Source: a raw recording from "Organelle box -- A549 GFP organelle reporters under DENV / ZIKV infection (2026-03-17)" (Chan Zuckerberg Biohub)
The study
Live A549 human lung adenocarcinoma cells, each well carrying one GFP-tagged organelle marker, were imaged in 3D every 6 h on a spinning-disk confocal, uninfected or infected with dengue or Zika virus.

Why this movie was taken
It is one field of uninfected control well B4, one of 17 uninfected fields (wells A4, B4) with this marker, for comparison with nine dengue fields (well C4). It was not chosen for what it shows. Left: GFP-tagged SLC3A2, a plasma membrane marker, as a maximum projection that may not span the cells' whole depth; gamma 0.7, fixed contrast, bright parts can saturate. Right: label-free phase of the same field, one plane, reconstructed from brightfield. There is no nuclear or infection channel. Scale 0.353 µm per pixel. Five frames, at 0, 6, 12, 18 and 24 h after the first frame; no virus was added to this well. Cells can move, divide or detach unseen between frames. Bleaching, drift and focus are uncorrected. Fields of one well may overlap and are not independent replicates.

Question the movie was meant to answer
Without virus, do cell number, cell shape and the distribution of the SLC3A2 signal change over 24 h, and if so how?

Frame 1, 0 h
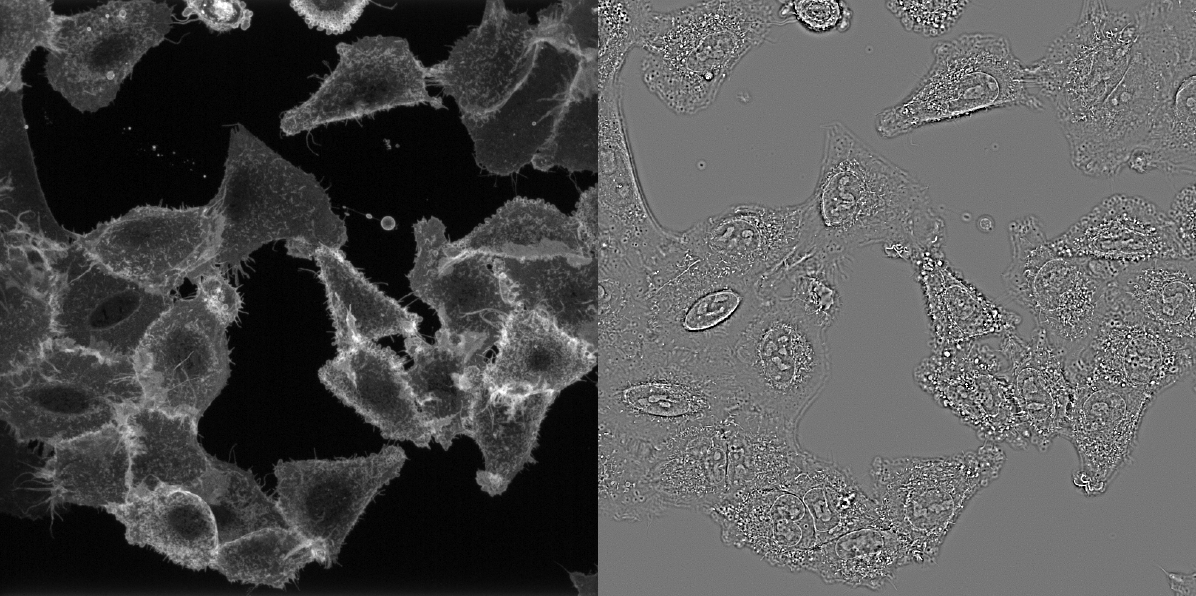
These A549 cells, a lung adenocarcinoma line with alveolar type II-like features, carry GFP on SLC3A2 (CD98hc). From other work, this single-pass glycoprotein pairs with light chains such as LAT1 and xCT, brings them to the cell surface for amino acid exchange, and also interacts with integrins (PMC10562705), linking nutrient uptake to adhesion. The series asks how growth and movement alone alter cell number, shape and marker distribution over 24 h, as a baseline for infected wells.

About thirty cells, some cut off by the field edge, form a subconfluent, loosely connected epithelial sheet covering roughly 60% of the substrate. SLC3A2 lies mainly at the plasma membrane: it outlines fine edge protrusions and short rods over the cell surface, probably microvilli, and is dim over nuclei. It is brighter along many contacts, where folded or overlapping membranes add up in the projection, so this need not mean local enrichment. Signal also differs between flat, smooth-edged cells and compact, ruffled ones, reflecting thickness, surface folding or expression.

Most cells are well spread, with intact nuclei and nucleoli in phase, as expected in interphase. Of two rounded cells at the upper border, one already carries large SLC3A2-rimmed blebs and bright signal within its outline, so it is probably dying; the other, cut by the field edge, has a scalloped margin and could be mitotic, spreading or detaching. Beaded membrane remnants on bare substrate, one strung beside a spread cell, suggest earlier retraction or migration.

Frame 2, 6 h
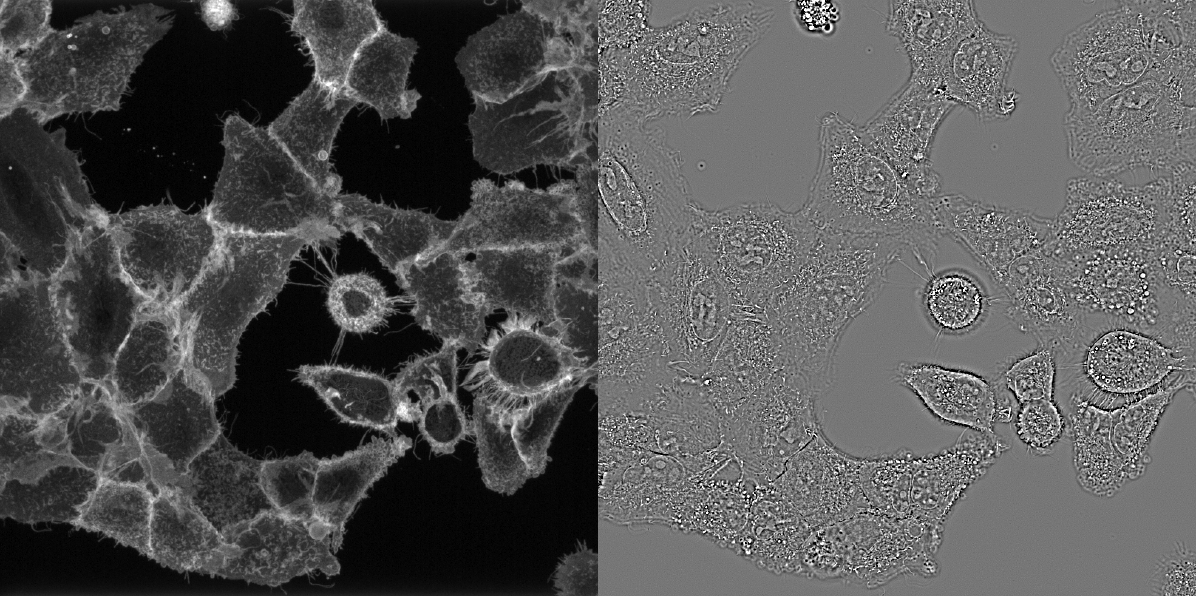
The sheet is growing by division as well as remodelling by migration. In two places beside the lower openings, a spread cell that had a single nucleus at 0 h is replaced by two cells with closely apposed nuclei and a straight SLC3A2-lined wall between them, the arrangement expected of new daughters, although the divisions themselves fell between frames. The flat triangular cell, whose upper side faced open substrate at 0 h, now shares a straight SLC3A2-lined border with a neighbour, part of a bridge toward the upper cell group.

In the central gap, a cell has rounded up but stays tethered to neighbouring cells or nearby substrate by thin SLC3A2-positive retraction fibres. A large oval cell to the right, where a spread cell with one nucleus lay before, has a similar fringe. Rounding with fibres left at former adhesions fits mitosis, when cortical tension rises and focal adhesions disassemble (PMC9106588), but interphase cells losing adhesion also round up with retraction fibres (PMC10165398), so without a DNA marker early detachment remains possible. The rounded cell's dark centre probably means the projection misses its top.

The blebbed cell at the upper border has become more compact, suggesting continuing death. Near the place of its rounded neighbour are spread cells, which could be that cell respread, its daughters, or the wedge-shaped cell that lay just below. Cell number is modestly higher. SLC3A2 remains mainly at the surface.

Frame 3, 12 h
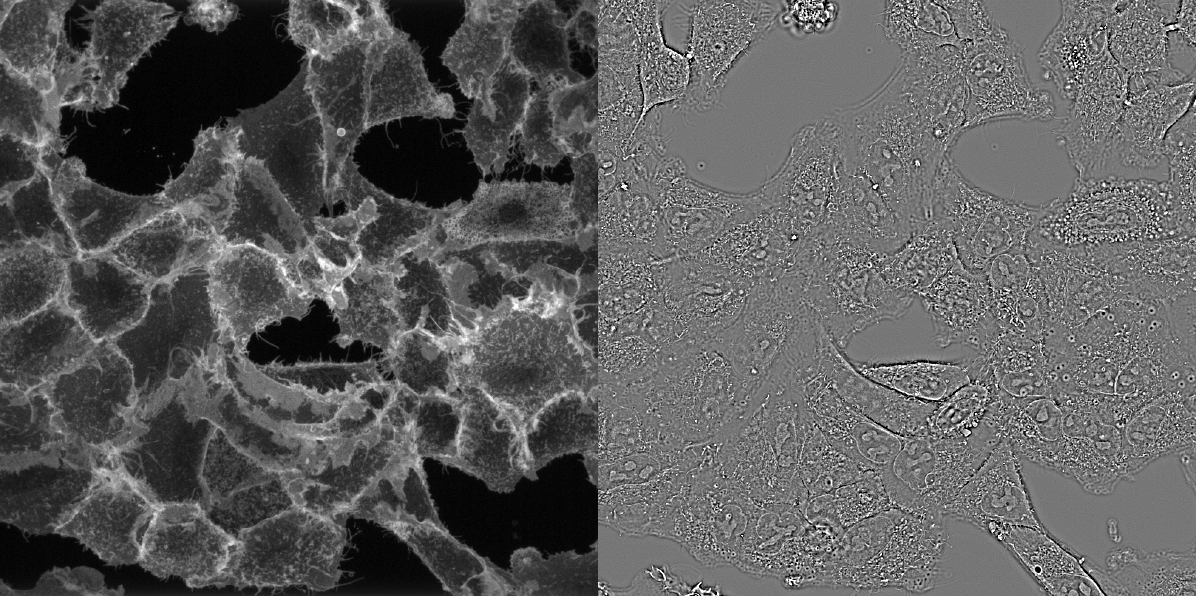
The cells have closed much of the open substrate by spreading and migrating into it, covering a little over 80% of the field, and the loose groups now form a more continuous sheet. The blebbed, probably dead cell remains at the upper border, so this is the same field and not a stage shift. The central gap has shrunk to a small opening, and broad, smooth SLC3A2-positive sheets with ragged edges curve along its lower side. These are probably thin lamellae sliding over or under neighbours, and the doubled membrane would explain their brightness without extra SLC3A2.

Neither the tethered round cell nor the fringed oval cell is still rounded. Spread cells occupy the first site, which fits mitotic exit and respreading better than death, though daughters cannot be traced across 6 h. At the second lies one large flat cell with two closely apposed nuclei and no SLC3A2-lined wall between them; its surface rods run on uninterrupted. A single nucleus was there at 0 h, so the oval cell probably went through mitosis but failed to complete cytokinesis, leaving a binucleate cell, although fusion between frames cannot be excluded. Phase shows more nuclei, so cell number has risen, through division, immigration or both. One granular cell to the right, its margin already scalloped earlier, now carries ring-like SLC3A2 and a beaded margin, possibly blebs. Elsewhere, SLC3A2 remains mainly at the surface.

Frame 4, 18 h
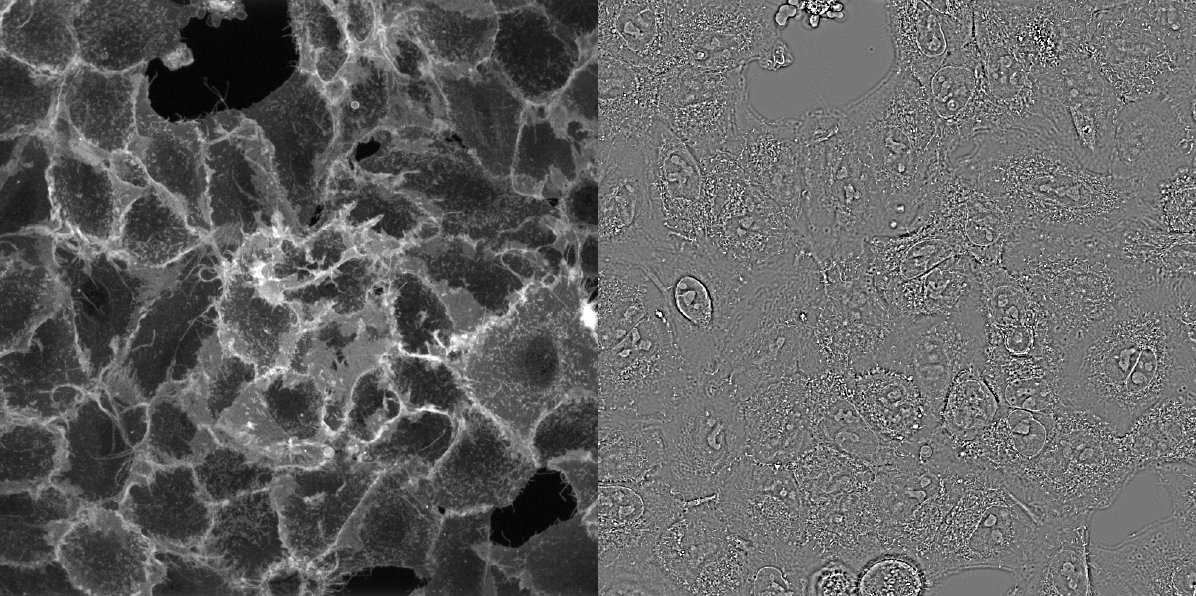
The sheet has become nearly confluent, covering about 95% of the field, as cells advanced from several sides and met. The central opening is covered, the one at upper right is reduced to slits, and the remaining gaps are smaller. Where the central opening was, a smooth, brighter SLC3A2 patch with ragged holes probably marks lamellae overlapping in two layers, with the holes showing a single layer. Overlap at many contacts suggests that cells do not simply halt on meeting. Curved SLC3A2-positive fibres near junctions on the left are probably stretched protrusions or retraction fibres.

Many cells are now more compact and polygonal, and phase shows more crowded nuclei, consistent with continued division plus immigration. The large flat cell to the right still holds two apposed nuclei with no SLC3A2 wall between them, so binucleation has lasted at least 6 h and is not just a pause before abscission. Two rounded cells at the lower border may be mitotic or detaching; beneath the larger, SLC3A2 forms a dark-centred ring with radiating fibres, the same fringe as the tethered cell at 6 h, and its top probably rises above the projection. The blebbed body at the upper border persists. A spread granular cell occupies the beaded cell's place without its beaded margin, arguing against progressive death there. SLC3A2 remains mainly at the surface.

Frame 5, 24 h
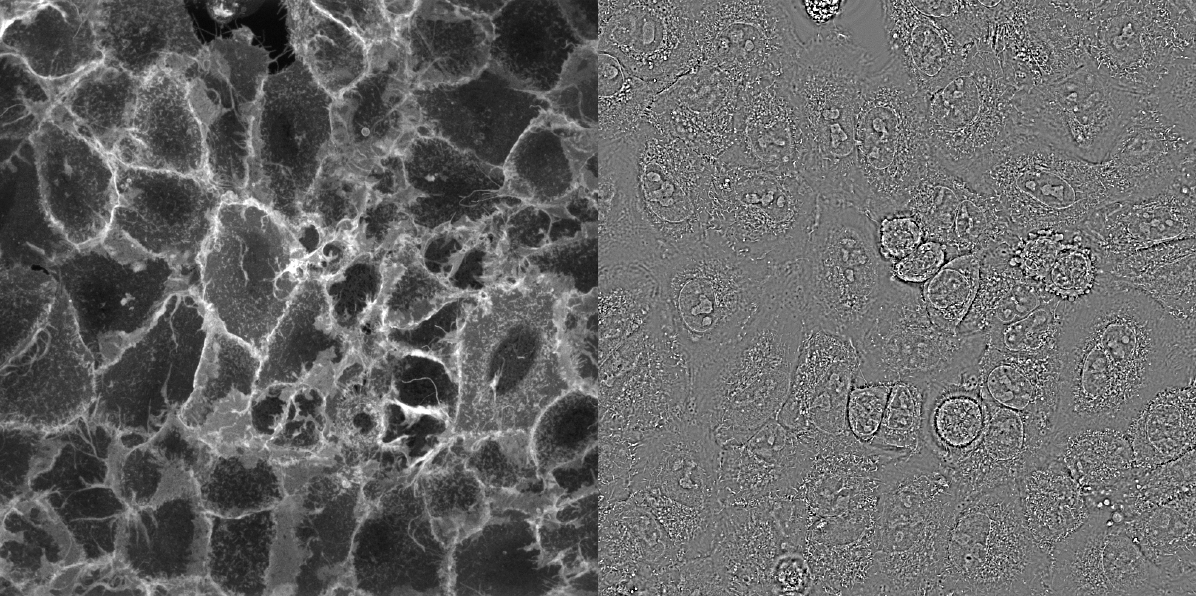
The A549 cells have sealed most of the remaining substrate, covering about 99% of the field, and are packing into a near-continuous sheet. The lower openings have closed, and cells have advanced into the largest remaining gap, at the upper border, leaving a small remnant. Many cells have crisp, polygonal SLC3A2 borders, although overlapping lamellae and thin fibres still cross junctions.

Division probably continues. Near the centre, two compact cells share a flat interface, as recently divided daughters would, and a nearby smooth, round cell is a mitotic candidate, over a dark-centred SLC3A2 halo like that of the tethered cell at 6 h. Another adjoining rounded pair sits over small, bright-rimmed SLC3A2 rings, perhaps their narrow footprints, with the cell tops missed by the projection. A lobed, granular cell to their right could instead be blebbing or dying. The flat cell farther right remains binucleate, its two nuclei now partly separated under one sharp SLC3A2-poor oval with no membrane wall between them. The lower-border rounded pair is no longer recognisable; a small granular body nearby may be a remnant of one, so their fate is unknown. The compact body at the upper border persists.

Over 24 h, cell number roughly doubles through probable division plus migration, and cells go from spread to crowded. SLC3A2 remains mainly at the surface, its pattern changing with contacts, overlap and rounding; no lasting internal redistribution is evident.

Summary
These A549 cells form an epithelial sheet that grows by division and closes gaps by migration. SLC3A2, known from other work to carry amino acid transporters to the surface and to interact with integrins (PMC10562705), here traces their membrane protrusions, contacts and overlaps. At 0 h, spread cells form loose groups covering about 60% of the field. By 6 h two spread cells have each been replaced by a pair sharing an SLC3A2-lined wall, and a cell tethered by retraction fibres in the central gap and a fringed oval cell to its right are probably mitotic. By 12 h spread cells occupy the first site, consistent with mitotic exit, while the second holds one flat cell with two nuclei and no wall between them, probably a failed cytokinesis; it stays binucleate to 24 h. Broad lamellae curve along the shrunken central opening. By 18 h that gap is covered and brighter patches suggest membranes lying two deep. By 24 h the sheet covers about 99% of the field, with many compact, polygonal cells, a mitotic candidate and probable recent daughters near the centre. A blebbed, probably dying or dead cell persists at the upper border from 0 h. No division is followed from start to finish.

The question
Partly answered. Cell number rises about twofold between 0 and 24 h (roughly 30 to 60 nuclei, counted by eye), through probable division plus an unknown share of immigration. Cell shape changes from spread with free edges (0 and 6 h) to crowded and often polygonal (18 and 24 h), with transient rounding clearest at 6 and 24 h. SLC3A2 stays mainly at the surface throughout, but its pattern moves from free edges to contacts, overlaps and fibres as the sheet closes. No lasting internal pool appears, though a projection could hide a small one. Mean signal over covered area rises about 1.3-fold as the sheet closes, but brightness cannot establish abundance, given overlap, possible missing cell tops and uncorrected bleaching. Two other uninfected fields, one from each well, also fill in and brighten over 24 h, so the trend is not peculiar to this field, but three fields cannot define variation between wells.

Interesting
1. Lamellae appear to overlap beneath or above neighbours at 12, 18 and 24 h, which could mean weak contact inhibition of locomotion. Fairly confident of overlap, less of its cause. Test: mix cells with two differently coloured membrane labels, image every few minutes in 3D, and compare E-cadherin-depleted cells.

2. SLC3A2-positive beads lie on bare substrate, many in the same places, at 0, 6 and 12 h, and fibres cross junctions later. Migrating cells may leave behind membrane carrying SLC3A2 and perhaps integrins, as retraction fibres or migrasomes do. Moderately confident of membrane remnants, unsure of migrasomes; one hollow sphere strung on a fibre at 0 h is about 5 µm across and may instead be a shed bleb. Test: fast imaging with tetraspanin-4 and β1-integrin labels.

3. One mononucleate cell appears to become binucleate after rounding at 6 h, with two nuclei in one SLC3A2 outline at 12, 18 and 24 h. Confident of two nuclei in one cell, moderately of failed cytokinesis, since rounding and division fell between frames. Its nuclei lie under a sharp SLC3A2-poor oval at 24 h, as single nuclei do in flat cells at 0 h, probably because the projection misses membrane raised above them. Test: image every few minutes through full depth with a DNA label and a second membrane dye.

